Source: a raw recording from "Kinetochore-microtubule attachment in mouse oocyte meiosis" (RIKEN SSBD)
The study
In mitosis, correct kinetochore-microtubule attachments are thought to be stabilized when stretching moves them away from Aurora B kinase. The authors ask how attachment stability is regulated in meiosis I of mouse oocytes, including the roles of Aurora B/C, phosphatase and Cdk1.

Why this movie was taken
It is one of a collection for following kinetochores and chromosomes in live oocytes, with the Aurora B/C inhibitor AZD1152 added 3 h after nuclear envelope breakdown. The file name contains "AZD", but the frame of addition is not recorded and the set may include untreated controls, so treatment is unsure. Left: confocal fluorescence, maximum projection of 17 planes 1.5 µm apart; green is mEGFP-CENP-C (kinetochores), magenta H2B-mCherry (chromosomes). Right: transmitted light, middle plane only. 0.119 µm per pixel, 30 µm field; 41 frames about 5.06 min apart, 0 to 202.6 min; stage at the first frame not recorded. 17 frames are missing and black. Whole-field jumps are probably re-centring. Images are smoothed, gamma 0.8, fixed contrast per channel, bleaching uncorrected; the projection hides depth. Microtubules are not labelled.

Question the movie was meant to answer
How do the arrangement and positions of chromosomes and kinetochores change, if at all, in this oocyte over the recorded time?

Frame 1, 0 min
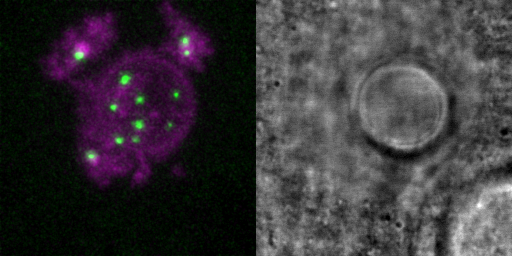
This fully grown mouse oocyte is still in late prophase I or only just leaving it: the transmitted-light plane shows a smooth, sharply bounded sphere about 10 µm across, most likely the intact nucleolus inside the germinal vesicle. H2B-mCherry marks diffuse chromatin forming a shell around the sphere, with lobes reaching into the nucleoplasm, the "surrounded nucleolus" arrangement known from oocytes ready to resume meiosis. Individual bivalents have not condensed. CENP-C resolves into only about a dozen foci of unequal size, although 20 bivalents carry 40 centromeres, so several centromeres probably share each focus, as in clustered pericentromeric heterochromatin; overlap in the projection may add to this. Most foci lie over the nucleolus, and a few sit on brighter chromatin in the outlying lobes.

In other mouse oocytes, rising Cdk1 activity dissolves the nucleolus, condenses chromosomes and breaks down the envelope. Microtubules from many acentriolar organizing centres then build a spindle over hours, and homologous kinetochores gain stable attachments gradually as bivalents align and stretch. The study asks whether Aurora B/C, phosphatase and Cdk1 set that stability. If AZD1152 is used here, its planned addition 3 h after breakdown is still ahead, so this frame is a pre-treatment starting state.

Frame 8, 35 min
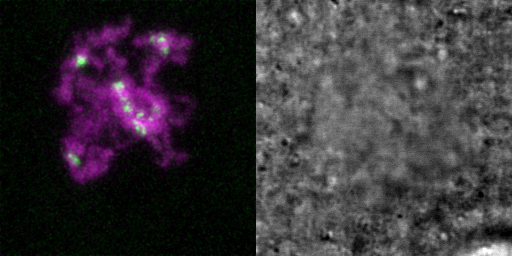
The oocyte has left prophase arrest. Its nucleolus still stands intact at 20 min but has gone by 35 min, and the chromatin shell around it has collapsed into a compact, ring-like mass several micrometres across. H2B-mCherry is brighter and more threadlike, so chromosomes are condensing, though single bivalents still cannot be traced. Rising Cdk1 activity probably drives both changes, as known from other oocytes.

CENP-C foci already look loosened or double at 20 min; now they are smaller and more numerous, crowded along the collapsed mass, while outlying clusters stay apart. Shared centromere clusters are probably resolving, and losing the nucleolar surface draws the rest together; this need not involve microtubules.

The germinal vesicle outline, faintly visible at 20 min, is no longer distinct, so envelope breakdown probably fell between 20 and 35 min. AZD1152 given 3 h later would then come around 200–215 min, at or beyond this recording's end.

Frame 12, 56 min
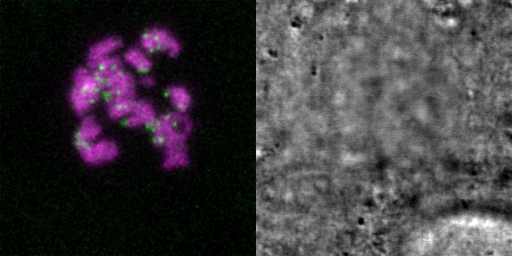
The oocyte is turning its chromatin into separate, compact chromosomes. At 35 min H2B-mCherry marked lacy threads around a collapsed ring; by 46 min the ring has merged into broader masses, and by 56 min these are dense, smooth-edged bodies with clear gaps. Several outlying bodies look like single bivalents or small groups, while the centre is still too crowded to resolve. Condensin-driven compaction under high Cdk1 activity probably underlies this, as in other oocytes. The chromosomes form a loose, irregular cluster about 15 µm across, slightly tighter than before, with no belt or plate.

CENP-C also changes in two ways. A diffuse signal coats the whole chromosomes, rising about threefold between 35 and 46 min and then starting to fade; H2B-mCherry does not fade with it, so bleed-through is unlikely. Envelope breakdown probably lets cytoplasmic mEGFP-CENP-C reach the chromatin. Meanwhile the clusters break up: bright patches at 46 min become smaller, dimmer, mostly separate foci, with their summed signal only slightly lower, so protein is probably shared out among individual kinetochores rather than lost. Many foci now lie at chromosome edges, as expected for telocentric mouse chromosomes, and several outlying ones face the group's interior.

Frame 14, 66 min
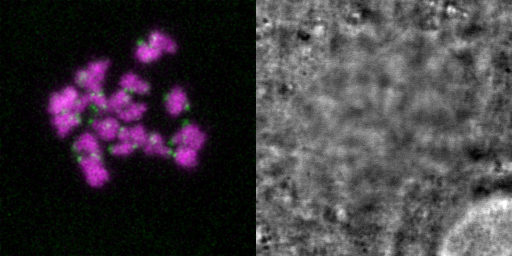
The oocyte is now separating its condensed bivalents. The crowded centre seen at 56 min opens at 61 min and divides by 66 min into compact bodies with clear gaps, and the whole group widens from about 15 to 18 µm. Neighbouring chromosomes move in different directions, so re-centring cannot explain the spread, though rotation or shifts in depth could contribute. Condensation alone would shrink each body without pushing the bodies apart, so early microtubules are now the more likely drivers. In other mouse oocytes, a growing microtubule ball moves chromosomes outward before they gather into a belt; no belt has formed here.

CENP-C resolves further into single or paired foci at chromosome edges. One isolated body, probably a bivalent, has foci on opposite sides by 61 min and keeps them at 66 min, about 3 µm apart. These could be its homologous kinetochores facing apart, but orientation alone does not show stable attachment or tension. Several foci still face the interior of the group.

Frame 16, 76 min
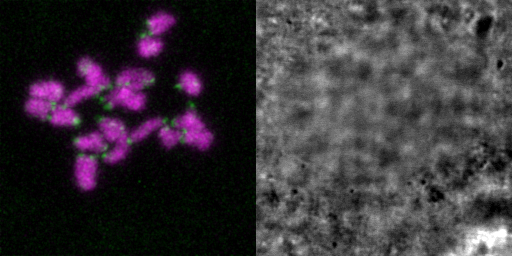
The oocyte's chromosomes keep moving outward, and the group widens from about 18 to 22 µm as its centre opens. The H2B-mCherry bodies are also smoother and more rod-like, so condensation is still advancing. Neighbours move apart in different directions, and the outermost pair separates into two bodies, which again favours pushing by early microtubules.

Many CENP-C foci sit at chromosome ends facing the interior or a neighbour, while several arms point outward. Two foci cap the inner end of one peripheral rod, for example. In other mouse oocytes, microtubules push arms outward, partly through chromokinesins, while kinetochores interact with the central microtubule ball. That could explain this polarity, but the projection hides orientation in depth.

The isolated bivalent still has one focus just off its inner side and another on its outer half, but the outer one now overlies chromatin and their spacing falls from about 2.7 to 2.1 µm. A modest tilt in depth could do this, so loss of the opposed arrangement is not shown. One slender body, about 5 µm long, has foci at both ends, but these may belong to neighbours. No belt has formed.

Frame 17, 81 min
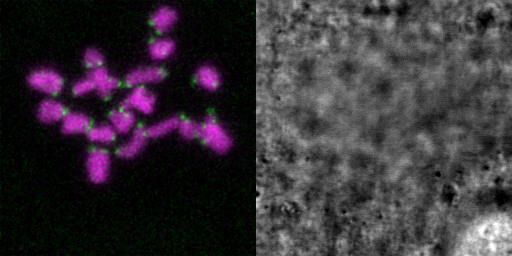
The oocyte keeps spreading its bivalents, now mostly along one axis: the group widens from about 22 to 24 µm, while its other dimension stays near 21 µm. Neighbours separate locally. Two overlapping bodies at one edge move clearly apart, as do two overlapping central bodies. About 18 H2B-mCherry bodies can now be told apart, close to the expected 20 bivalents. Early microtubules still probably drive the spread, although shifts in depth could expose overlapping chromosomes.

One newly exposed central bivalent appears as a rod with CENP-C at both ends, about 4.3 µm apart, or 5 µm if the outer of two adjacent foci at one end belongs to it. The slender body keeps its end foci, about 5 µm apart, and a curved neighbour has a similar arrangement, but foci where bodies touch cannot be assigned with confidence. These may be homologous kinetochores facing apart. Telocentric bivalents joined near their distal ends can form such rods without tension, so this shows neither stretching nor stable attachment. The rods point in different directions, some peripheral bodies still face kinetochores inward, and no belt has formed.

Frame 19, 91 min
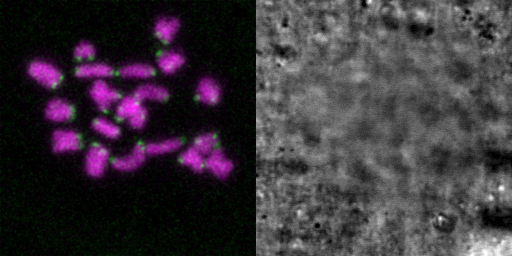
The oocyte has largely stopped spreading its bivalents and is now rearranging them. The group stays about 24 µm wide, while its other dimension falls from about 21 to 19 µm. As central and edge overlaps open, about 20 H2B-mCherry bodies can be told apart, matching the expected number of bivalents.

The slender bivalent keeps a CENP-C focus at its outer end after its neighbour moves away, so that earlier uncertain focus probably belongs to it. Two other rods now lie end to end, with foci at their outer ends and crowded signal where they meet. The rods measure about 4.5–5 µm, no longer than before, so their homologous kinetochores may face apart without evidence of growing tension.

Many peripheral bivalents keep kinetochores toward the interior and arms outward, often with two foci on the inner edge. Early microtubules probably impose this polarity. Several rods are now roughly parallel, possibly hinting at a shared axis, but others differ and no clear belt has formed.

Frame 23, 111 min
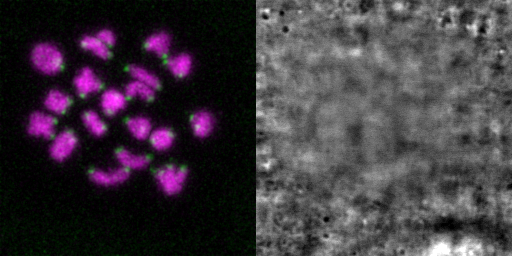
The oocyte is still reorganizing its bivalents within a loose ball, without lining them up. The group narrows from about 24 to 22 µm while its other dimension stays near 20 µm, making it rounder, and bivalents still occupy both the centre and the rim. No belt is evident, though the projection could hide one seen end-on.

The shared axis hinted at by the parallel rods at 91 min has not developed: the end-to-end pair is gone and elongated bivalents lie at mixed angles. The slender bivalent, if correctly followed across the missing frames, has bent, and its end CENP-C foci have drawn closer, from about 4.8 to 3.7 µm. It and its curved neighbour turn both ends inward and bulge outward. This argues against sustained stretching, although tilt could shorten the spacing.

Most rim bivalents keep kinetochores inward, and the crowded edge group now does too. Continued microtubule pushing on arms, with weak or transient kinetochore attachments, probably explains this.

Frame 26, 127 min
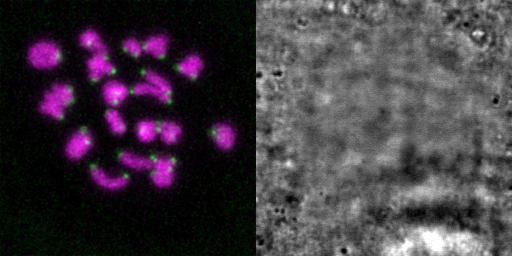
The oocyte is still shuffling and turning its bivalents without gathering them into a belt. One isolated bivalent moves about 2.5 µm outward, kinetochore still facing inward, while several on the opposite side shift inward and two come to overlap. The ball therefore lengthens from about 22 to 24 µm while its other dimension stays near 19 µm. Such opposing movements cannot come from re-centring, and probably reflect microtubules pushing and pulling on individual chromosomes.

Orientations remain changeable. One of two rounded central bivalents loses the CENP-C focus on its outer side, and foci now lie between the pair, suggesting rotation. The lower of two adjacent curved bivalents straightens, and its end foci separate from about 2.7 to 4.5 µm. Kinetochore pulling could do this, but so could unbending or less tilt. The other two curved bivalents hold their foci about 3.5–4 µm apart, so no general stretching is evident; attachments are probably still mostly unstable.

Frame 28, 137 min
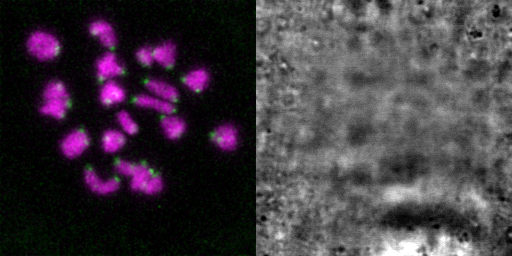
The oocyte is still sorting individual bivalents inside a loose ball, with no belt yet. The two rounded central bivalents that shared a kinetochore-rich contact move apart, if correctly followed across the missing frame: their centres go from about 3 to 7.5 µm apart, and the right-hand one now has a CENP-C focus facing two nearby rods. The small rod between them and the rim shifts the opposite way to its rounded neighbour, so microtubule forces on single chromosomes are the likely cause. Their earlier contact was therefore probably transient.

Those two nearby rods, crossed at 127 min, now lie straight and parallel, with foci at both ends. Their spacing rises only slightly, to about 4.1 and 4.9 µm, which unbending could explain. The isolated curved bivalent stays bent, and its foci draw closer, from about 4 to 3.5 µm. Bi-orientation may be starting locally, but nothing shows general tension. Most rim bivalents still point kinetochores inward.

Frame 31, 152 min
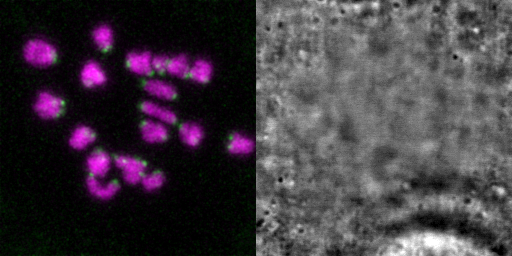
The oocyte is clearing chromosomes from the middle of its ball and concentrating several on one side. A gap about 5 µm across opens where rounded bivalents and the small rod lay, although two missing frames make their paths uncertain. The whole group widens from about 25 to 27 µm as the isolated rim bivalent moves further out. Microtubule forces probably drive these rearrangements.

The two parallel rods keep CENP-C at both ends but separate sideways, and a third, shorter body now lies alongside at a similar angle with foci near its ends. This persistence suggests that bi-orientation is becoming more stable locally. Tension is still not evident: end-to-end spacing falls to about 3.9 and 4.2 µm, and the curved bivalent remains bent.

Many other kinetochores still face inward. The emptier centre could be an early belt seen obliquely, but the scattered outliers make a completed belt unlikely, and projection prevents a firm conclusion.

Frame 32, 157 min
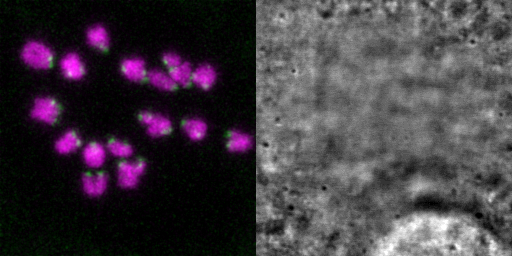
The oocyte keeps clearing the middle of its chromosome ball without enlarging it. The empty centre widens to about 7–9 µm, while the group stays near 27 by 20 µm. Two bivalents on one side move outward by about 2 µm, and the two longest rods, parallel at 152 min, move apart from about 3 to 5 µm. One joins the upper row and the other overlaps the shorter body. Microtubules filling the centre probably push chromosomes toward a ring, which would suit an early belt seen end-on, but depth and distant outliers leave this open.

The breakup of the parallel set weakens my 152 min suggestion of stabilizing local bi-orientation. The rod in the upper row still has CENP-C at both ends, about 3.7 µm apart, so it shows no stretching. The curved lower bivalent becomes a compact block, its foci closing from about 3 to 1.4 µm and both facing inward. Folding or tilt could do this; sustained opposing pull is unlikely.

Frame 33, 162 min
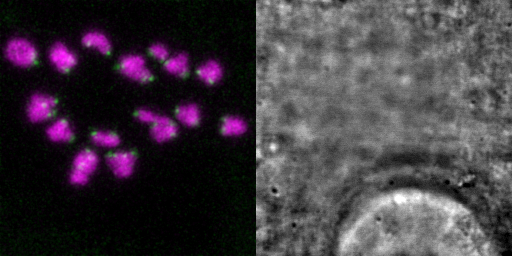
The oocyte is rearranging individual bivalents around a chromosome-poor centre rather than completing a belt. The centre stays open, about 9 µm across, while the group lengthens from about 27 to 28 µm and flattens from about 20 to 18 µm. Neighbours move in different directions: the upper row's outermost pair separates from about 2.7 to 3.9 µm, while its two-ended rod slides onto a neighbour. Below, a rounded bivalent and the compact block come to overlap. Local microtubule forces probably drive this, though depth shifts could contribute to the overlaps.

Kinetochores still mostly face inward. One upper bivalent opens into an outward-bulging crescent with CENP-C toward both ends, and a V-shaped lower one becomes a wedge, its foci along the inner edge about 2.3 then 2.7 µm apart. Pushing on arms could maintain this polarity. A slender central rod protrudes further from its rounded neighbour with CENP-C at its tip, but its other kinetochore cannot be assigned, so sliding and stretching cannot be separated. General tension remains unproven.

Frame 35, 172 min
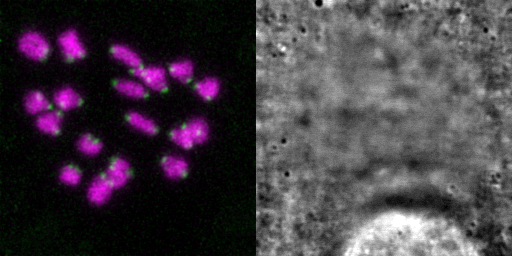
The oocyte is turning several bivalents onto a shared axis while its chromosome group becomes more compact. The group shortens from about 28 to 24 µm and broadens from about 18 to 21 µm, with outlying bivalents closer in and rods now in the formerly sparse centre. This weakens my end-on ring reading from 157 min.

Three straight rods now lie nearly parallel with CENP-C at both ends, as expected if homologous kinetochores face opposite poles. If correctly followed across the missing frame, one is the upper crescent, straightened with its foci separating from about 2.6 to 3.9 µm, and another is the slender central rod, now free of its rounded neighbour. An emerging bipolar spindle probably orients them. Their spacings, about 3.6–4 µm, do not exceed earlier rods, so unbending suffices without general stretching.

Several shorter neighbours have similarly angled foci, but many bivalents on the opposite side keep kinetochores inward. Earlier parallel sets broke up, so stability remains unproven.

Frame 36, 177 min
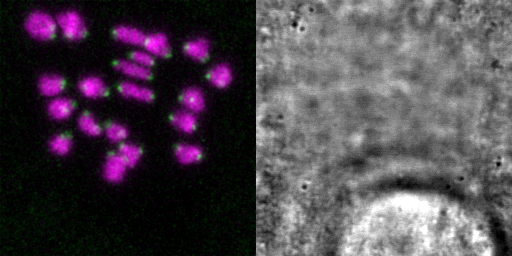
The oocyte is extending the shared axis: the aligned bivalents persist, and more join them. The three rods from 172 min, if correctly followed, turn closer to parallel; two draw together, their centres going from about 4.2 to 2.6 µm apart. A small rod, partly hidden behind a rounded bivalent before, emerges between rods with CENP-C at both ends. Several shorter bivalents on the far right now carry foci along a similar axis, one rotating into it. An emerging bipolar spindle is the likeliest cause, strengthening my 172 min reading.

The two clearest rods lengthen modestly between foci, from about 4.0 to 4.4 and 3.6 to 4.0 µm. Early opposed pulling or less tilt could do this, and earlier rods reached 5 µm, so tension remains unproven.

The group stays about 24 by 20 µm. Opposite the rods, bivalents still point kinetochores inward, but one leaves its cluster and moves toward the rods. The stacked rods could form part of a belt, though none is complete.

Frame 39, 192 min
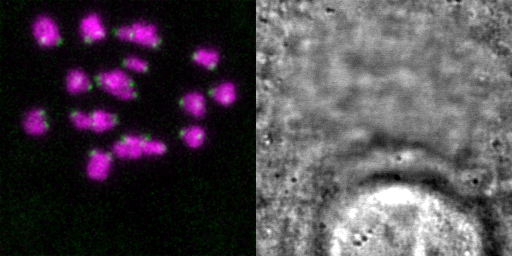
The oocyte keeps its central bivalents on a shared axis while its outer bivalents remain unaligned. Two missing frames make paths uncertain, but the small rod persists at the same angle. The two long rods now probably overlap as one mass with paired CENP-C foci at each end, about 4 and 4.4 µm apart, no further than before. The mass has brighter H2B-mCherry than either rod had alone, so the rounded bivalent that was approaching them may lie over or under it. Below them, two bivalents that were angled apart come together in a row with foci at its outer ends. These form a loose, uneven stack across the rod axis, which could be an early belt on an emerging bipolar spindle. Persistence for at least 20 min supports bi-orientation more than earlier transient sets did, but not general stretching.

On both sides, bivalents still mostly point kinetochores inward. Two on the far right now show mainly an inner focus, so the alignment I described there at 177 min was not clearly retained. The group stays about 25 by 20 µm, so its chromosomes have not congressed. Attachments are probably uneven between bivalents.

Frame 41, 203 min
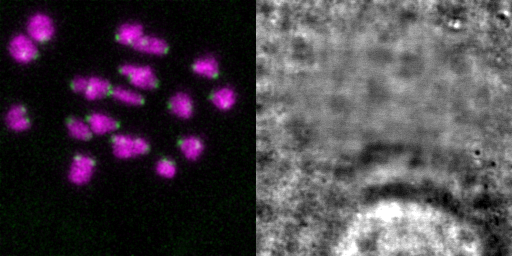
The oocyte is consolidating a central stack of bivalents on a shared axis while others stay outside it. One missing frame makes paths uncertain, but the row below the overlapping rods has separated into two bivalents, each with CENP-C at both ends, about 2.9 and 3.5 µm apart. The overlapping rods' mass has also been rearranged, and a distinct slender rod now spans about 3.8 µm between foci. The stack has lasted about 30 min while neighbours shifted, which favours bi-orientation on an emerging bipolar spindle. Spacings no greater than before still give no evidence of general stretching.

Outlying bivalents mostly keep kinetochores inward. Two on one side move outward and come together, lengthening the group from about 25 to 27 µm, while one opposite moves about 1.4 µm toward the stack. A small bivalent leaves the stack's lower edge. Attachments therefore probably remain uneven.

The recording ends in prometaphase I, without full congression or homologue separation. AZD1152, if used as planned, would have had little or no time to act, so these rearrangements cannot be credited to it.

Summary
The oocyte leaves prophase arrest and reaches an unfinished prometaphase I. At 0 min, chromatin surrounds an intact nucleolus and centromeres share about a dozen CENP-C foci. The nucleolus is lost between 20 and 35 min, and envelope breakdown probably falls in the same interval. A diffuse CENP-C signal then floods the chromosomes, peaking among the frames kept at 46 min and slowly fading, probably because cytoplasmic protein gains access to chromatin. Chromosomes condense while centromere clusters resolve (35–56 min), probably under rising Cdk1 activity. Bivalents spread outward from about 15 to 24 µm (56–81 min), and about 20 bodies can be told apart by 91 min.

From 91 to 162 min they turn, bend and exchange neighbours in a loose group whose centre opens late. Most rim bivalents keep kinetochores inward and arms outward. Microtubules probably push the arms while kinetochores gain and lose attachments. From 172 min, central bivalents share an axis with CENP-C at both ends, and by 203 min they form a loose stack, as expected on an emerging bipolar spindle. In other mouse oocytes an apolar, spherical spindle likewise becomes bipolar before bivalents stretch (PMC12457643). Outliers remain, and no homologues separate.

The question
The movie answers partly. Chromosomes change from a perinucleolar shell (0 min) to a collapsed mass (35 min), a spreading group (66–81 min), a disordered ball with kinetochores mostly inward (91–137 min), a group with a sparse centre (152–162 min) and a partly aligned stack (172–203 min). CENP-C shows some bivalents probably becoming bi-oriented. Spacing between the ends of rod-shaped bivalents stays about 3–5 µm. In another recording of the set, which loses its nucleolus at about the same time, aligned rods reach about 6–6.5 µm by 165–180 min. Stretching would therefore have been recognizable here, and this oocyte had probably not reached it.

Projection, missing frames and unlabelled microtubules prevent firm tracking or tests of attachment. The recording ends around or before planned AZD1152 addition, so it cannot show the inhibitor's effect, and it does not test phosphatase or Cdk1 either.

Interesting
1. Rod-shaped bivalents already span about 5 µm between kinetochores at 81 min, without a shared axis. Crossover position may set this length, so spacing up to about 5 µm is a poor measure of tension. Confidence is moderate. Measuring spacing in 3D before and after nocodazole, with crossover sites mapped, would test it.

2. Early parallel rods break up (91–111 and 152–157 min), whereas the later stack lasts about 30 min. Bi-orientation may be attempted repeatedly before something stabilizes it, such as spindle bipolarity or rising phosphatase activity. Confidence is low to moderate. Labelled microtubules, cold-stable fibre assays and complete 3D tracking would test it.

3. At 203 min, several outliers lie beyond the two ends of the stack's axis, with kinetochores toward the stack. They may sit outside the spindle, near or behind its poles, held out by pushing on their arms. The other oocyte has similar outliers at about 150 min, and its group is compact by 213 min, so the arrangement may be a passing stage. Confidence is low, because no pole is visible. Pole and microtubule markers, plus disruption of the chromokinesin Kid, would test it.

